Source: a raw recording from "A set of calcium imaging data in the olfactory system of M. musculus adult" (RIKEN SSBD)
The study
In vivo two-photon calcium imaging of the adult mouse olfactory system, from sensory neurons and their axon terminals to mitral/tufted (M/T) cells. The collection compares activity during nasal airflow (natural breathing, artificial sniffing or continuous flow) and during odors at several dilutions.

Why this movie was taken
It is one odor trial, citral 1:100 (dilution inferred from the file name), in a living tracheotomized mouse with artificial sniffing, one cycle per 0.6 s (inferred). GCaMP3 reports calcium in M/T cells (dendrites in glomeruli, inferred). Both panels show the same 509 x 509 µm field, 1.99 µm per pixel. Left: fluorescence in gray, lightly smoothed. Right: dF/F against the mean of 48-53 s, blurred 4 µm: black no change; red, yellow, white increasing; blue, cyan decreasing. There are 88 frames, 0.429 s apart, each a 3-frame running mean, covering 39.9-77.3 s of an 81 s recording. Stimulus times are not recorded; onset near 55 s is inferred from similar trials. There is no motion or bleaching correction, and sniffs are not resolved; fast flicker or banding may be aliasing.

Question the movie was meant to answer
Does calcium change across this field around the time of citral delivery, and if so where, when and in which direction?

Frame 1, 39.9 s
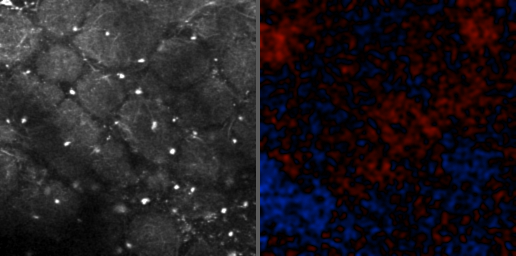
The field lies in the glomerular layer of the olfactory bulb, where mitral and tufted (M/T) cells spread their dendritic tufts inside round glomeruli. GCaMP3-bearing processes fill these roughly 80-150 µm units with fine fibrous texture, while the darker seams between them probably hold unlabelled juxtaglomerular cells and vessels. The compact bright spots in the seams could be strongly labelled processes or autofluorescent material; their form alone does not identify them.

From other work, each glomerulus collects axons from sensory neurons expressing one odorant receptor. Their glutamate excites the M/T tufts, and local interneurons restrain both the axon terminals and the tufts, so an odor can raise calcium in some glomeruli and lower it in others. Artificial sniffing can itself drive these cells, since many sensory neurons also respond to airflow pressure. Citral will test which glomeruli change on top of that background.

Now, well before the inferred onset, the M/T tufts show no strong activation. Calcium signal is slightly above the later reference in a few glomerulus-sized patches and slightly below it elsewhere, most clearly in a dim region where low fluorescence exaggerates ratios. These weak, broad differences probably reflect ongoing airflow-related or spontaneous activity, although slow drift in focus or brightness could produce the same pattern.

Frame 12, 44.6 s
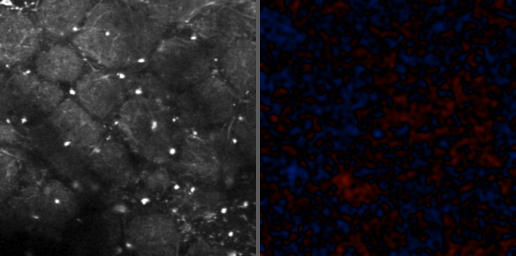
The M/T tufts remain at baseline, with no glomerulus building a sustained calcium rise or fall over these 5 s. The weak, broad differences seen at 39.9 s are already halved one frame later, and later patches shift place and change sign. The dim glomerular region that began about 7% below reference moves slightly above it, then below, then above again by 42.5 s. The slightly raised patch beside it now is no stronger than these earlier swings.

Such quick reversals weaken my earlier suggestion of slow drift. The first frame probably averages fewer recording frames than the rest, so its stronger pattern need not mean stronger activity. M/T tufts probably fluctuate with spontaneous synaptic input and airflow-driven sensory input, but 0.6 s sniffs sampled every 0.429 s would alias into a slower rhythm of about 1.5 s, and averaging three frames would then remove about four-fifths of it. A calm map therefore does not show that airflow leaves these cells silent, and any one-frame event is stretched to about 1.3 s. Small pulse- or breathing-related focus shifts remain possible, although the glomeruli and their fibres stay in place. A citral response should therefore stand out by being stronger, confined to glomeruli and lasting beyond this flicker.

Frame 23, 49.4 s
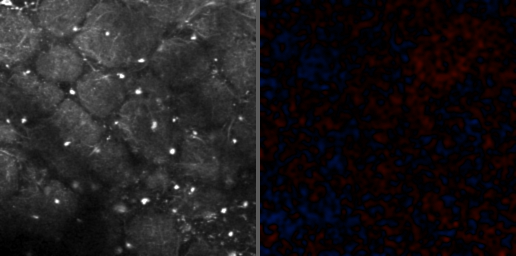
The M/T tufts are still fluctuating around baseline, with no glomerulus holding a change for more than a second or so. The raised patch noted at 44.6 s stays up at 45.5 s, then breaks up by 46.3 s. The small round glomerulus goes from slightly low, to raised at 47.6 s, to slightly low again now. Two neighbouring glomeruli dip together at 48.5 s and recover by 49.4 s, as a weak rise appears over the dim glomerulus and its neighbours.

Several of these patches roughly match single glomeruli or adjacent pairs. That fits tufts sharing sensory input within each glomerulus, probably with local inhibition adding to the swings, though focus jitter could also follow neuropil edges. The changing locations argue against a field-wide drift, but aliased sniffing still prevents reading a rhythm. From about 48 s the frames contribute to their own reference, so the calmer map need not mean quieter cells.

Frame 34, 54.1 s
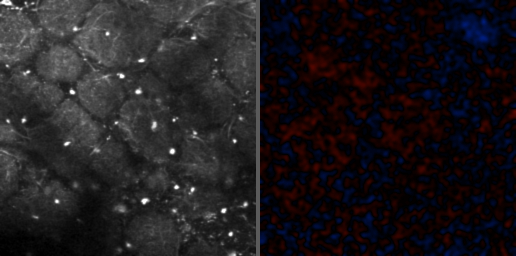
Most M/T tufts are still fluctuating around baseline, but one patch about 70 µm across, roughly one glomerulus wide and just beyond the dim glomerulus, is holding a fall. It is below reference at 52.4, 53.2 and 54.1 s, and it is most compact now. The other changes reverse. A weak, widespread dip at 50.2 s is gone by 51.1 s, and the elongated glomerulus and its surroundings rise at 52.4 s, then fade. The dim glomerulus dips at 53.2 s and recovers while its neighbour stays low, so the two are not simply swinging together.

This local fall could reflect weaker airflow-driven input or stronger periglomerular inhibition of those tufts; a small focus shift is also possible. It starts inside the reference window and before the inferred onset, so it is not yet evidence of citral suppression, though the onset time itself is uncertain. Whether it deepens and outlasts the flicker is the test. No glomerulus shows sustained excitation.

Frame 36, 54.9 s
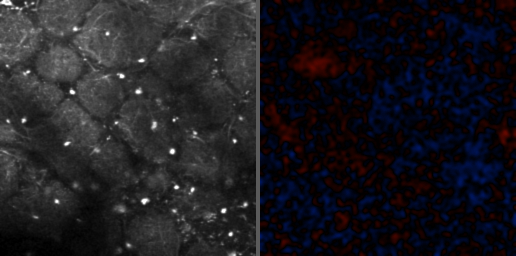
The M/T tufts of one round glomerulus, about 90 µm across, stand about 5% above baseline. The rise fills most of the glomerulus and largely stops at its border, as expected for sensory input shared by one receptor's tufts, and it is slightly larger than this glomerulus's earlier swings. It barely builds, however: it is 4.5% at 54.1 s, 5.1% at 54.5 s and 5.5% now. Because each frame averages three, one brief event near 54.5 s would look the same, so the apparent persistence adds little. An airflow-driven or spontaneous swing fits as well as the inferred citral onset. In a repeat citral trial the same glomerulus also rises early, to about 9%, which makes pure chance somewhat less likely.

The local fall at 54.1 s fades rather than deepens, which argues against its being sustained citral suppression. A weaker, broader dip instead spreads over the dim glomerulus and tufts farther from the raised one. Interneuron inhibition recruited by odor could cause this, but similar broad dips have already reversed within a second, as has focus-like jitter.

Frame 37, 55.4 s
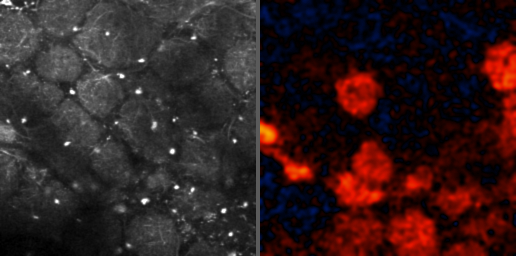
M/T tufts in about ten separate glomeruli are now activated together, within a single 0.43 s step. This is the first change far above the earlier flicker. The strongest rises, about 40%, are in a glomerulus cut off by the field edge and a nearby patch of processes. Several whole glomeruli fill to their borders, including the pear-shaped central one and the brighter of two large lower glomeruli, while other neighbours stay near baseline. Fluorescence itself brightens in some, and fibres hold their places, so a focus shift is unlikely.

Citral probably reached several receptor types at once, whose sensory axons release glutamate onto their own tufts. The running mean blurs onset by about a frame and may still dilute the size. Airflow alone did not produce this pattern in the previous 15 s, and a repeat citral trial activates the same glomeruli within about a frame of this time, so the response is tied to the trial rather than spontaneous.

The glomerulus I flagged at 54.9 s is back near baseline, so that rise was not the start of sustained excitation; whether it was airflow-driven, spontaneous or a faint first trace of odor stays open. The weak dips elsewhere remain within flicker and do not yet show inhibition.

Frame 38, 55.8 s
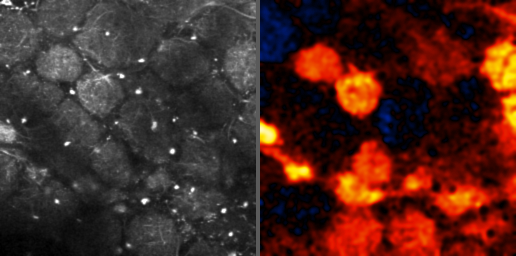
Citral's excitation is strengthening and recruiting more glomeruli. M/T tufts in the round glomerulus at the upper left go from baseline to a clear rise in one step, filling it to its border about one frame after its immediate neighbour. The glomerulus at the opposite field edge, at the same height, was already active, so line-by-line scanning alone cannot explain the lag. Its sensory neurons probably needed more odor or another sniff to drive their tufts, or early inhibition delayed them.

Glomeruli active at 55.4 s differ in growth. The neighbour brightens strongly, unevenly across its tufts, and the edge glomeruli also intensify, while the pear-shaped glomerulus near the centre gains little. Input strength and GCaMP3 expression could both set these differences, and the running mean smooths the steps.

One corner glomerulus now shows a more uniform weak fall, and an unresponsive glomerulus dips along one side. Interneuron inhibition is possible, but neither yet outlasts flicker.

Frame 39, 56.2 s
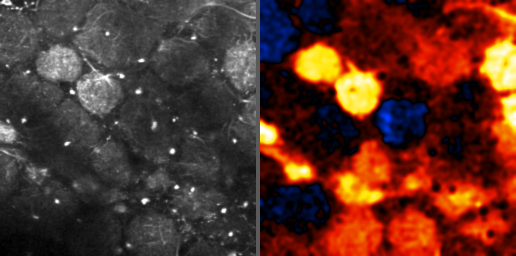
Citral is now separating the glomeruli in both directions. The M/T tufts of one glomerulus next to the strongly excited round pair have lost calcium: the dip along one side at 55.8 s now fills about 100 µm, stopping near its borders. The corner glomerulus stays low, and a weaker fall gathers in the dim lower-left region. Because neighbours rise meanwhile, a general focus shift or dimming fits poorly. Active glomeruli probably recruit periglomerular and short-axon cells that inhibit these tufts or their sensory terminals, cutting airflow-driven activity; citral blocking their receptors is also possible. Persistence still has to be shown.

Excitation keeps growing, but unevenly. The late round glomerulus has nearly caught its neighbour, so its lag reflected delay more than weak drive. The edge glomeruli intensify and a broad glomerulus beside them strengthens modestly, whereas several lower ones gain little, perhaps because their input or local inhibition has already levelled off.

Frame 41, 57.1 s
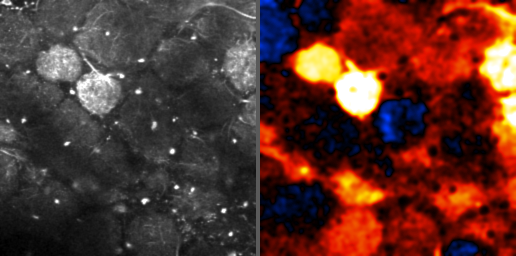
Citral's excitation is splitting into brief and lasting responses. M/T tufts in the glomerulus cut off by the field edge, among the strongest at 55.4 s, drop from about 110% above baseline at 56.2 s to 33%, and its nearby processes from about 98% to 42%. The pear-shaped central glomerulus falls from about 42% almost to baseline, and the brighter of the two large lower glomeruli loses half its rise, while its dimmer neighbour holds near 38%. Meanwhile the lower of the round pair still strengthens, the opposite-edge glomeruli stay high, and a broad upper glomerulus rises late. The late-starting round glomerulus peaks at 56.7 s, then slips slightly.

Because other glomeruli are still gaining, loss of odor or a shared dimming cannot easily explain the decay. Sensory neurons of some receptor types probably adapt sooner, or periglomerular inhibition cuts their glutamate release; GCaMP3's slow decay means calcium may have dropped even earlier.

The suppressed glomerulus beside the pair and the corner one remain low, supporting real suppression, though no longer yet than the pre-odor fall. Tufts at the lower edge, raised by about 10-16% until 56.2 s, have slipped just below baseline, so brief excitation there seems to be turning into suppression.

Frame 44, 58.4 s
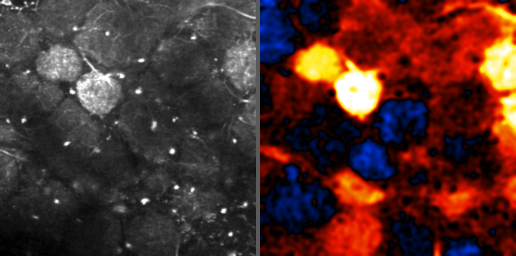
Citral's suppression is spreading while its strongest excitation holds, and part of it now falls on tufts that citral first excited. The pear-shaped central glomerulus, about 40% above baseline at 56.2 s, crosses it between 57.1 and 57.5 s and is now about 12% below across its roughly 80 µm. This second central suppressed glomerulus ends sharply beside a still-excited patch. The lower-edge tufts make the same switch, to about 13% below. By contrast, the glomerulus beside the round pair and the corner one fell without visible excitation first. Their falls have now outlasted the pre-odor dip, so brief flicker no longer explains them. The dim lower-left region also falls further.

Interneurons recruited by active glomeruli could suppress both groups. In the switching group, however, the tufts' own sensory axons may release less glutamate after intense drive, losing even their airflow-driven input. In other mice, suppressed M/T calcium was nearly always accompanied by suppressed glutamate input (PMC8059884), which favours lost input.

The lower of the pair stays high, though the map saturates there. Its partner and the opposite-edge glomeruli decline modestly. The left-edge glomerulus returns nearly to baseline, its processes dip just below it, and the brighter large lower glomerulus reaches baseline. Drive to these tufts has probably weakened.

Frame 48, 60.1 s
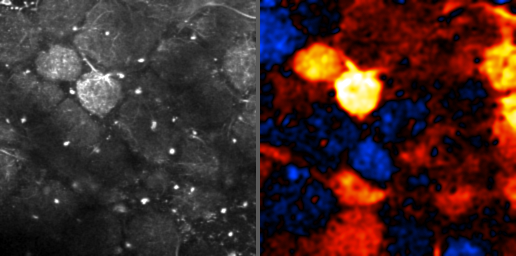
Citral's excitation is now ebbing slowly while its suppression persists. M/T tufts in the lower of the round pair slip out of map saturation by 60.1 s, and their partner and the opposite-edge glomeruli lose calcium step by step, the upper edge one from about 118% to 68% since 58.4 s. GCaMP3 would usually report a complete loss of drive faster than this, so sensory input probably continues but weakens through receptor adaptation or inhibition of the axon terminals; falling odor concentration is also possible.

The broad upper glomerulus's weaker rise fades too, and tufts below it drift to baseline or just under. The dimmer large lower glomerulus and the patch above it barely change, at about 28% and 37%, so shared dimming fits poorly. Its brighter neighbour, which faded from 57.1 s, stays at or slightly below baseline, so two glomeruli side by side turned the same odor into a plateau and a brief pulse.

The second central, lower-edge and corner tufts stay low. The processes near the opposite field edge, strongly excited at 56.2 s, now lie about 12% below baseline, a third example of brief excitation followed by suppression. The fall beside the pair becomes patchier, whereas a weak one widens below the pair. Inhibition may be outlasting the excitatory peak, although reduced airflow-driven input could also sustain these falls.

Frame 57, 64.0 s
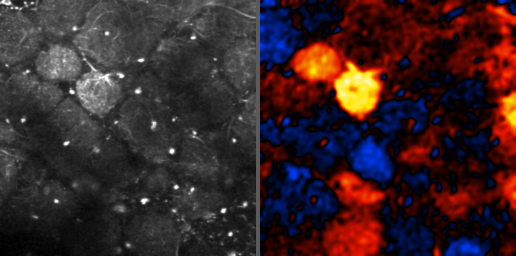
Citral's excitation keeps decaying at a different rate in each glomerulus, while the suppressed tufts stay low. Of the two neighbouring opposite-edge glomeruli, the upper one loses most of its calcium rise stepwise by 64.0 s, whereas the lower one dims only modestly. The round pair also slips slowly, and its lower member remains strongly active. Such gradual decay over 4 s is too slow for GCaMP3 clearance alone, so input is probably still arriving but weakening. Receptor adaptation or terminal inhibition could differ between these glomeruli; a falling odor concentration would also spare the more sensitive receptors longer.

The large lower glomerulus holds its plateau, and the second central glomerulus has now stayed suppressed for about 6 s. Its depth does not track the upper edge glomerulus's decay, so that glomerulus is probably not its main source of inhibition. The fall beside the pair thins at 61.4 s and returns by 62.3 s, and another beyond it waxes and wanes weakly; these look like fluctuating inhibition or airflow-driven input rather than new suppression.

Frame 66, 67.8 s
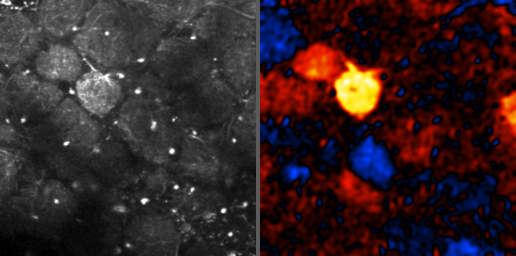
Citral drive probably stops near 67 s, and some tufts respond to its end by rising. M/T tufts in the large lower glomerulus hold about 25% through 66.6 s, halve by 67.4 s and approach baseline at 67.8 s. The patch above them weakens, and the upper opposite-edge glomerulus and tufts near the lower bright-spot cluster return near baseline. The weak falls below the round pair and in the dim lower-left region lift over the same second, while the one beside the pair had already thinned by 66 s and now climbs above baseline. Excitation and suppression ending together fit odor removal better than adaptation or shared dimming. The plateau's abrupt end makes slowly falling odor less likely as the cause of the earlier decay.

The lower of the round pair, after 10 s of decline to about 79% at 66.9 s, turns upward to 94%, and tufts beside the pair toward the field edge go from about 9% to 17%. Lingering citral alone should not raise calcium. An offset response is likelier: release from inhibition, sensory neurons recovering as concentration falls, or a change in airflow when the odor valve switches.

The second central and corner glomeruli remain suppressed, so the fading lower glomerulus is probably not their main source of inhibition; lingering inhibition or reduced airflow-driven input could sustain them.

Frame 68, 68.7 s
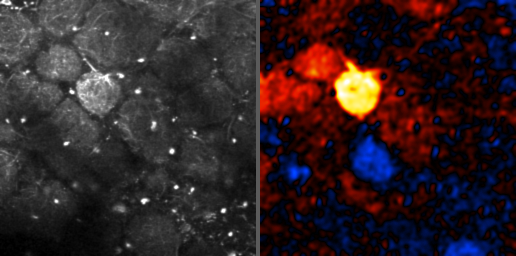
Citral's end is now driving two opposite changes, shutdown in some glomeruli and an offset rise in others. M/T tufts in the lower opposite-edge glomerulus, still clearly active at 67.8 s, lose most of their calcium rise by 68.3 s and are near baseline at 68.7 s. In the same step the corner glomerulus leaves its long suppression and ends near baseline. The matching timing fits excitatory drive and its recruited inhibition ending together, although recovered airflow-driven input could also lift the corner tufts.

The lower of the round pair reaches about 104%, a quarter above its level at 66.9 s. Tufts beside the pair toward the field edge reach about 24%, roughly twice the rise they held during citral. The glomerulus beside the corner, the one beside the pair and tufts below the pair stand about 10% above baseline. These rises start together in separate glomeruli and recur in a repeat trial, so they are not flicker. Release from inhibition, sensory recovery as odor falls, or changed airflow could cause them. In other mice about 2% of responding glomerular regions responded at offset (PMC3578271). Tufts near the lower bright-spot cluster do the reverse and dip below baseline.

The second central and lower-edge glomeruli stay low. Unlike the corner one, both were first excited, so a lasting loss of their own sensory input is a good candidate.

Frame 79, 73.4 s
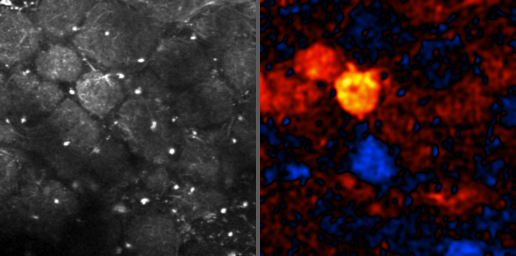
The offset response is now running down about 6 s after citral's probable end. M/T tufts in the lower of the round pair lose calcium steadily from their second peak near 68.7 s, about 104%, to 84% at 70.9 s and 56% at 73.4 s. The thin process joining that glomerulus fades with them, as expected if it is a dendrite of the same cells. This decline over several seconds is too slow for GCaMP3 clearance alone, so the tufts probably still receive or generate activity that dwindles. Tufts beside the pair toward the field edge also ebb slowly. The upper partner brightens again by 73.4 s, which may be only a fluctuation.

Tufts near the lower bright-spot cluster rise late: below reference at 68.7 s, they appear weakly at 69.6 s, reach about 18% by 70.9 s and persist to 73.4 s. The upper opposite-edge glomerulus follows a slower version of this course, dipping about 6% below baseline near 70 s and reaching about 10% above it now. Both were excited by citral, so a brief undershoot followed by rebound, or returning airflow-driven input, fits better than flicker.

The second central and lower-edge glomeruli remain about 17-19% low. Suppression this long after offset is hard to explain by fast synaptic inhibition alone; prolonged loss of airflow-driven input seems at least as likely.

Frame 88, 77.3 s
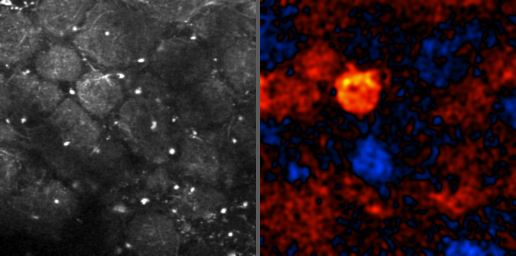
The offset excitation is still running down about 10 s after citral's probable end, without reaching baseline. M/T tufts in the lower of the round pair fall from about 56% to 39%, while those beside its attached process stay highest, so the tufts probably differ in lingering input, calcium clearance or labelling. Slowly clearing citral could prolong this decay, as could M/T firing that outlasts sensory input.

The second central glomerulus barely recovers, still about 16% low some 19 s after its fall began. Its suppression does not lift as the lower round glomerulus weakens, so that glomerulus is probably not its main source of inhibition. The lower-edge fall and that of the processes near the opposite field edge also persist. All three were briefly excited at citral onset, whereas the corner and beside-pair glomeruli, suppressed from the start, have left their suppression. A lasting loss of airflow-driven or spontaneous sensory input after intense drive fits this split better than shared inhibition. The tissue has moved sideways by less than 1 µm, too little to explain a whole glomerulus, though a local focus or baseline shift is possible.

The partner glomerulus repeatedly weakens and brightens, supporting fluctuation rather than renewed citral drive. The modest rise toward the field edge, the late one near the bright-spot cluster and that in the upper opposite-edge glomerulus all persist at about 11-16%, so rebound or restored airflow drive is likely.

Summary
M/T cells send dendritic tufts into glomeruli, where each tuft reads sensory axons of one receptor type while local interneurons restrain both. From 39.9 to about 55 s the tufts only fluctuated weakly, with aliasing and averaging hiding any sniff rhythm. At 55.4 s about ten glomeruli gained calcium together, and more joined at 55.8 s, as expected if citral drives several receptor types. Excitation then diverged: some glomeruli fell quickly by 57.1 s, others decayed over seconds, and the dimmer large lower one held a slowly declining plateau. Suppression came in two forms. The corner glomerulus and the one beside the round pair fell from about 56 s without prior excitation. The pear-shaped central glomerulus, the lower-edge tufts and processes near the field edge were excited first, then fell below baseline from about 57-59 s and stayed there. Near 67-68 s the plateau and several falls ended together, suggesting odor removal, and other tufts rose. The lower of the round pair climbed from about 79% to 104% at 68.7 s, then decayed to 39% at 77.3 s.

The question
Yes: calcium changes around citral delivery, in both directions and glomerulus by glomerulus. The movie answers where and in which direction clearly, and when partly. Comparing 54.9, 55.4 and 57.1 s shows excitation filling the round pair, the opposite-edge glomeruli and several lower ones. The frames from 56.2 to 64.0 s show sustained falls in others, and those from 66.6 to 68.7 s show the probable end with its offset rises. A repeat citral trial in the same field reproduces the main rises, falls and offset rises. Simultaneous changes of opposite sign with glomerular borders, and sideways movement under 1 µm, argue against focus shift or bleaching as the main cause. Stimulus times are inferred, onset is blurred by about a frame, and no blank-air trial was available, so citral rather than an airflow change as the cause, and inhibition as the mechanism, remain unproven.

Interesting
1. The lower round glomerulus rises again at probable offset, together with tufts near the field edge, and takes over 8 s to fade. Residual citral could prolong the fade but not easily cause the rise. Release from inhibition, sensory recovery as odor falls, or an airflow change at the valve could. The rise is clear, the cause uncertain; a blank valve switch, dilution series and axon-terminal imaging would separate these.

2. The tufts that stay low for about 19 s are those briefly excited first, while the purely suppressed ones recover near 67-69 s. Lost sensory input seems likelier than fast inhibition, with moderate confidence: in other mice M/T suppression nearly always accompanied less glutamate input (PMC8059884). A local baseline shift is possible. Repeating the trial with sniffing stopped, or with glutamate imaging, would test this.

3. The upper round glomerulus rose about 5% at 54.1-54.9 s, was near baseline at 55.4 s and responded strongly at 55.8 s. The repeat trial shows a similar small early rise, so a faint first odor or airflow signal is possible, but confidence is low because one raised frame explains the shape. Faster, sniff-locked imaging over repeated trials would decide.

